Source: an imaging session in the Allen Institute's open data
# A busy band of visual cortex that goes quiet when a running mouse stops

This mouse ran almost constantly while learning a visual task, and she nearly always stopped before licking for water. She braked more than 400 times in an hour. In a patch of her primary visual cortex, a typical stop briefly removed 30 to 60% of the estimated firing, depending on depth.

The loss was greatest in a thin band of cells, about 250 to 285 µm deep, that stood out in other ways too. Its cells were the most active and the least choosy about pictures, and many fired in the blank interval after a picture. Just 40 µm above them lay cells with quick, crisp responses to a picture's arrival and departure. Just 40 µm below lay large, quiet, selective cells.

All measurements here come from one session in one mouse. Mechanisms are interpretations, and results from other work are named as such.

## The circuit and the experiment

Primary visual cortex receives signals from the eye through the thalamus. In the textbook scheme they arrive mainly in layer 4, pass up to layers 2 and 3, and leave for other brain regions from there and from layer 5. Local inhibition and the animal's state set how strongly each stage responds.

A two-photon microscope followed 4,032 cell bodies in a column 400 µm wide, at eight depths from 49 to 325 µm, about nine times a second. The female mouse carried the calcium indicator jGCaMP8s in both excitatory and inhibitory neurons, which cannot be told apart here. The indicator was tethered to ribosomes, which confines it largely to cell bodies. Activity is given as fluorescence above a cell's baseline, in percent, and differences are given in percentage points.

Cell bodies were sparse at 49 µm, small and crowded through the middle (10.4 µm across at 247 µm), and larger at the bottom (12.4 µm). The column may therefore run from the edge of layer 1 to the top of layer 5, although the stated depths are shallow for that. No histology confirms the layers, so the cells are named by depth.

One of eight natural pictures flashed for a quarter of a second, followed by half a second of grey, over and over. When the picture changed, a lick 0.15 to 0.75 s later earned water. Licking before the change restarted the wait. This was the first training stage to use natural pictures, and no flashes were omitted. Five minutes of grey screen came before and after the hour of work. A 30-second film, shown ten times, ended the session.

## The mouse noticed more than her score shows

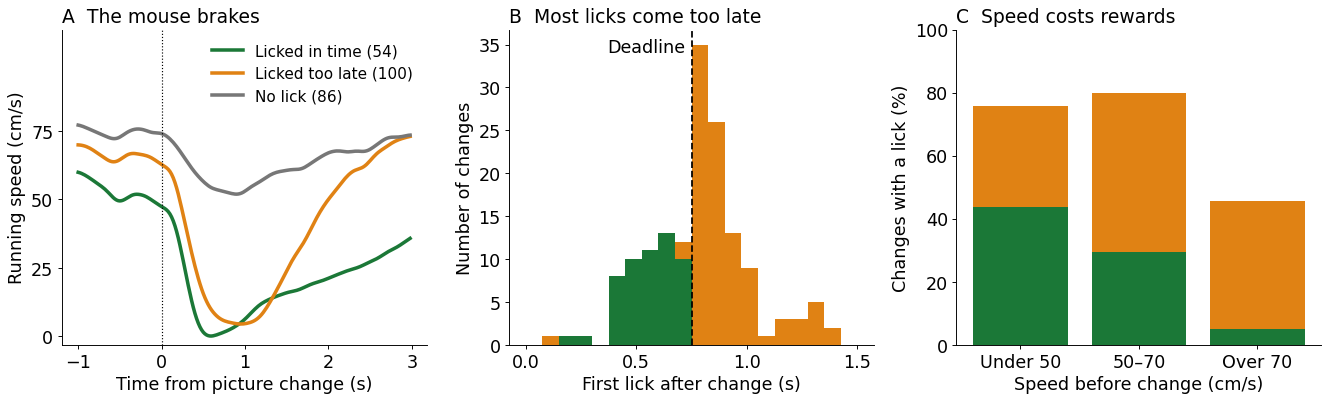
By the task's rules she was close to chance. She earned water on 54 of 240 changes (23%) and licked on 6 of 35 sham changes (17%). Her legs tell a different story. When running, she at least halved her speed after 74% of changes, against 27% of comparable repeats. Of her 186 misses, 100 drew a lick within 1.5 s. Her median reaction time was 0.81 s, just past the deadline.

Her median running speed was 58 cm/s, and 469 of her 470 licking bouts began only once she had slowed below 20 cm/s. The faster she was going, the later she licked (rank correlation 0.47). She won 44% of changes that came when she was below 50 cm/s, and 5% of those above 70 cm/s. At top speed she also let more changes pass altogether. She ran faster and won less as the hour wore on, but speed predicted misses even allowing for that.

She had probably learned that a change matters, but lost time in braking. Her habit also separates events that usually come together: there were changes without stops, stops without changes, and stops without licks.

## A dense code lies between two sparse ones

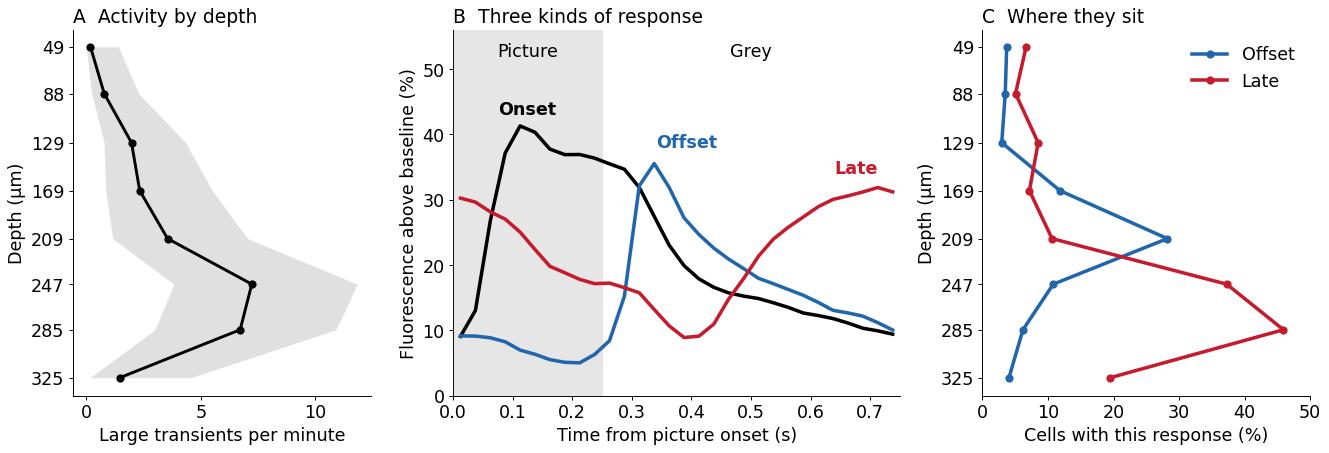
Large calcium transients, those exceeding 50%, typically peaked at 65 to 71% and lasted about 0.4 to 0.5 s at half height, whatever the depth. Their frequency differed greatly (panel A shows the median and the middle half of cells). The median cell produced 1.3 per minute at 88–129 µm, 2.9 at 169–209 µm, 7.0 at 247–285 µm and 1.5 at 325 µm. The cells at 247–285 µm are called the busy band below.

A given picture drove 38% of busy-band cells above 20% at some point in the flash cycle. It drove 8% of the upper cells, at 88–129 µm, and 16% of the deepest. On a scale where 0 means equal responses to all pictures and 1 means a response to only one, well-driven cells scored 0.22 in the busy band, 0.56 in the upper planes and 0.53 at the bottom. The most active tenth of the upper cells made 46% of the large transients there. In the busy band the top tenth made 25%.

Visibility explains part of the difference in rate. Among equally bright cells, the busy band led the upper cells by only 6.4 to 2.7 transients per minute. The difference in selectivity remained intact. Nor did the sparse code lose information: 100 cells from any one depth identified the picture on at least 85% of held-out flashes, and 100 of the deepest cells did so almost without error.

The strongest responders lay mostly outside the busy band. Forty-five of the 1,285 cells at 129 µm or above (3.5%) more than doubled their fluorescence, on average, for their favourite picture. So did 4 to 5% of cells at 169–209 µm and at the bottom, but only 11 of 1,121 busy-band cells (1%). The typical one of the 45 answered 88% of its picture's flashes and gave its second-best picture only a fifth of the response. After fifteen or more repeats it still kept 87% of the response it gave a few flashes into the run.

One possible explanation is that the selective cells sit far below firing threshold, held there by inhibition, and need a well-matched input to cross it. Busy-band cells may sit close to threshold, where many inputs suffice.

## Neighbouring depths mark the end of a picture differently

The quickest cells lay just above the busy band. Onset responses at 169–209 µm reached half height about 55 ms after a picture appeared. They took about 75 to 80 ms in the upper and deepest planes, and about 95 ms in the busy band. These figures are averages over many flashes, and their differences are more certain than their absolute values.

The same quick zone signalled a picture's disappearance (panels B and C). In all, 405 cells stayed quiet during a picture and then jumped by at least 10 points when it vanished, in both halves of the trials. They reached half height about 45 ms after the offset, typically for just one of the eight pictures. Such cells made up 28% of the population at 209 µm, 3% in the upper planes and 4% at the bottom.

The busy band did something slower. Its late-responding cells fell to a low point about 150 ms after the picture ended, then climbed through the grey interval, reaching half height about 260 ms after the offset. They made up 37% of cells at 247 µm and 46% at 285 µm, but only 11% at 209 µm. The 735 late cells across the column rose by 17 points after their preferred picture and by 2 points after the others. They reached 31%, against 8% on a prolonged grey screen, so they were doing more than returning to rest. Stray light from the monitor, which shifted the background by only 1 to 2%, cannot account for either response.

Activity that climbs toward the next flash can look like anticipation. In this task, inhibitory cells of the VIP class are known to ramp up when an expected picture is withheld (Garrett and colleagues, 2020, eLife). The late cells here are too numerous to be mainly of that class, and they seem to look backward. Their rise was already 12 points after the very first flash of a new picture, although the level they reached roughly doubled over the next dozen repeats. After the task's final flash, the 97 late cells tuned to that picture held a plateau through the time when the next was due. They faded about 1.5 s after the picture had gone. That happened only once, but it resembles an afterimage more than a timed prediction.

The quick cells probably receive direct thalamic input, for which a patch returning to grey is simply another step in brightness. The late response may be a rebound from inhibition, or an afterimage inherited from the retina. One guess is that the quick zone is the main input zone of layer 4, and the busy band is its lower part or its border with layer 5.

## Stopping turns the column down within a fraction of a second

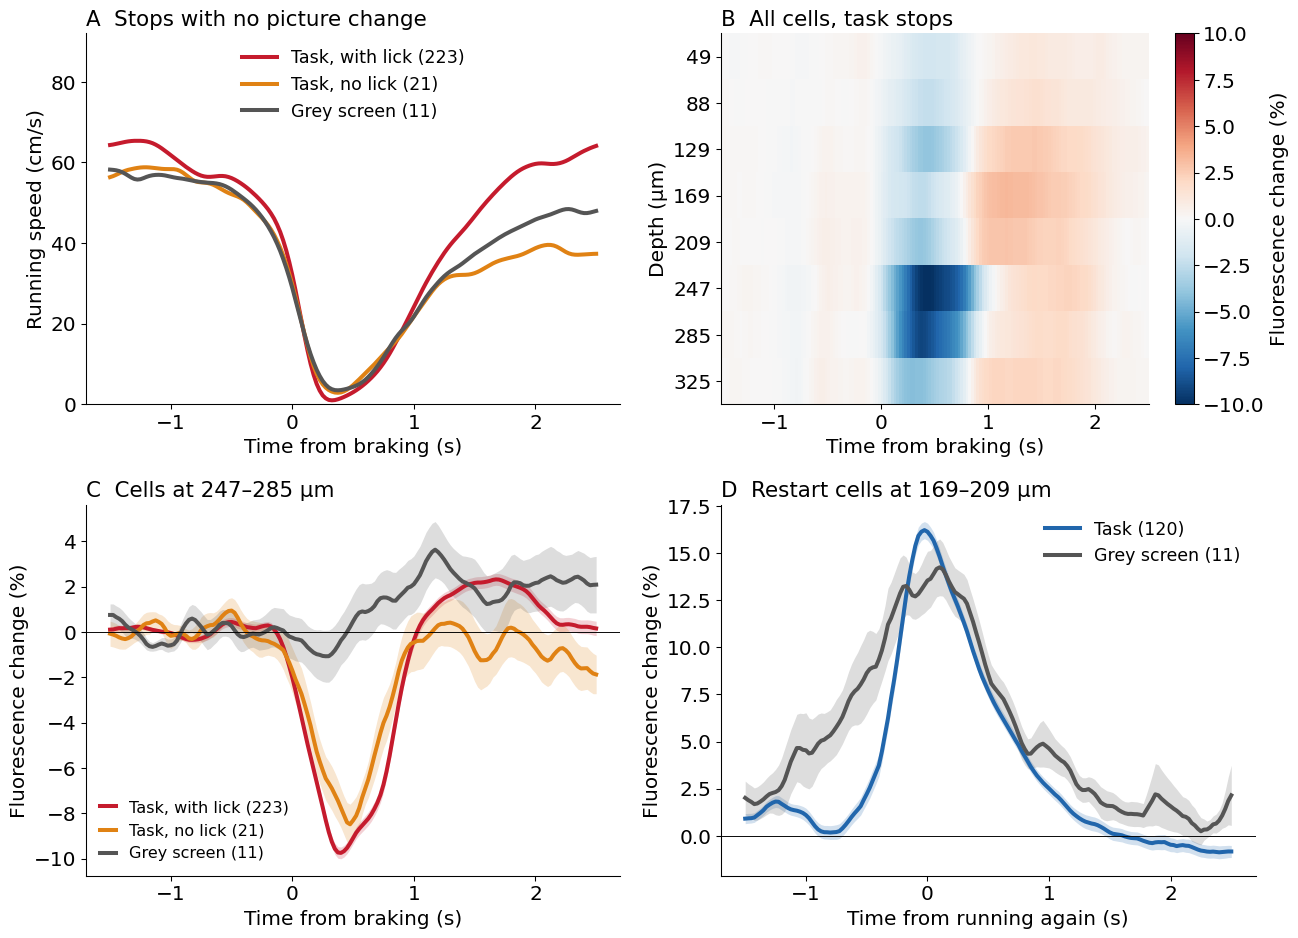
On average, a picture change was followed by a deep trough in activity. Braking accounts for it. The trough was missing when the mouse ran through a change, and it appeared at the 244 stops she made when nothing had changed.

At those stops, mean activity in the busy band was 0.3%, where steady running past the same pictures gave 8.7%. The band dipped at 243 of the 244 stops, equally in the early and late ones. Among its cells, 63% fell reliably by more than 5 points and 4% rose. Only 19% of upper cells fell that far. The dip reached half depth 0.13 s after her speed had halved, ahead of the typical lick at 0.27 s. It lasted about 0.7 s, roughly as long as the stop.

The busy band lost the most partly because it had the most to lose. Over the first half second, firing estimated from the calcium signal fell by about 60% both there and in the upper planes. It fell by about 30% in the quick zone and at the bottom.

Vision was weakened but continued. When a flash arrived during a standstill, the picture-specific response shrank to about a third of its running size in the busy band and to about half elsewhere. The cells still identified the picture on 78 to 92% of those flashes, so the eye cannot simply have been shut.

Licking was not required, since all 21 of these stops that lacked a lick also produced a dip, averaging 7 points. Movement of the brain is an unlikely cause. Eleven similarly abrupt stops in front of the grey screen gave no dip on average, and the dip persisted without any correction for background fluorescence. Outside the busy band, nearly silent cells dimmed by only 1 to 2 points. Inside it, however, the 31 cells with almost no large transients dimmed by 6 points. Either they had been firing steadily, or some of the signal is shared with surrounding tissue.

The busy band also dipped outside the task. During the film she never licked, and her stops were gentler. At eight of those nine stops, the band was less active than when she ran through the same scene on other passes. The average shortfall was 4 points, about half the task dip, while the other depths changed little.

Other work shows that running raises visual responses in the thalamus as well as the cortex (Aydın and colleagues, 2018, Nature Communications). It also shows that running affects excitatory cells more during visual stimulation than in darkness (Pakan and colleagues, 2016, eLife). That fits a dip that appeared with pictures and film but not with the grey screen, even though the band was active there too. The dip may be that amplification being withdrawn, perhaps already in the thalamus. If so, it is withdrawn within a few tenths of a second, which is quick for a general fall in arousal. A squint or shift of gaze at that moment could contribute, as no eye measurements were available.

## Other cells fire as she sets off again

As the busy band recovered, a burst of activity appeared above it. In the quick zone, 322 cells (26%) rose reliably as running resumed. So did 11% of upper cells and 18 to 19% of deeper ones. The quick-zone cells peaked almost exactly as the mouse passed 20 cm/s, and they peaked later when she stood for longer.

Their response held at 120 other stops that played no part in picking them out, where they rose by 12 points. Unlike the dip, it was just as strong with nothing on the screen. The same cells rose at all 11 restarts on the grey screen, again by 12 points on average.

These cells are not pure start signals. They averaged 12% during her rare long standstills and slow walks, against 4% when she ran above 60 cm/s. They may be held down by fast, steady running and driven by the shifts of posture and gaze that accompany getting under way. Whatever the cause, a single stop pushes cells less than 100 µm apart in opposite directions, with different timing.

## The cortex registered the changes that the mouse let pass

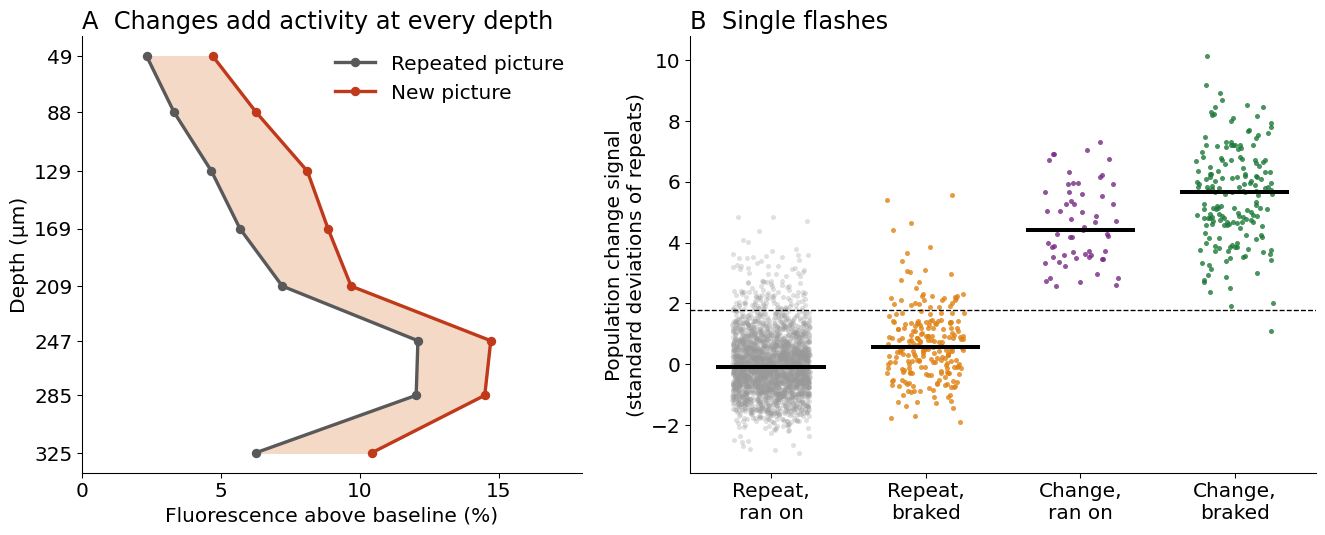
A new picture drove every depth harder than a repeat of that same picture. Between 0.1 and 0.22 s after onset, it added about 3 points in the upper planes, the quick zone and the busy band, and about 4 at the bottom (the shaded gap in panel A). What differed most was the activity beneath that excess. A change therefore reached 1.9 times the repeat level in the upper planes, 1.45 times in the quick zone, only 1.2 times in the busy band and 1.7 times at the bottom. The pattern held in both halves of the session. On changes that she ran through, most of the excess was gone by the next flash.

The cells with the largest change responses were mostly still tied to particular pictures. Only nine in the whole column gained more than 10 points for all eight. This fits adaptation, in which inputs used by the repeated picture weaken while a new picture finds fresh ones. A network with such weakening synapses has been shown to reproduce both neural activity and mouse errors in this task (Hu and colleagues, 2021, PLoS Computational Biology). The excess is already present at the presumed input depths, so it could be inherited from the thalamus, built within the cortex, or both.

The population signalled change far more reliably than the mouse acted on it. A weighted sum of the cells, tested on held-out trials and set to flag 5% of repeats (the dashed line in panel B), caught 174 of the 175 changes at which she braked. It also caught all 59 that she ran through. The busy band alone caught 94% of changes, as many as the upper cells did. The full sum flagged 15% of the repeats at which she wrongly stopped and licked, three times the usual rate but still a small minority.

The change signal was somewhat stronger when she braked, especially near the surface. That difference was no longer reliable once picture identity, running speed and time in the session were allowed for (a correlation of about 0.1 for the weighted sum, and no reliable relation at any single depth). At this stage of learning, her errors seem to arise mostly beyond this patch of cortex, in deciding and acting.

## The largest response came when the film began

No picture change matched the start of the film, which followed five minutes of grey. Mean activity across all cells jumped from about 10% to 29% over half a second. The highest comparable value during the task was 16%. On the nine later passes, the opening second gave only 4 to 11%. Those passes followed the film's own ending, so rested synapses and surprise are both plausible causes of the first surge. Rest alone may not be enough, since the task's brief first flash also followed five minutes of grey and gave only 11%.

The film also reached cells that the pictures had barely distinguished. Of the cells with little preference among the eight pictures, 38% followed the film reproducibly, with a correlation above 0.6 between alternate passes. A quiet cell was thus often one that had not yet met its stimulus.

Even here vision and movement were entangled. With no reward on offer, her running fell into step with the film, averaging 36 cm/s in its first two seconds and 93 cm/s around the tenth. Given how strongly stops shaped this column, some of its apparent response to the film may reflect what the film made her do.

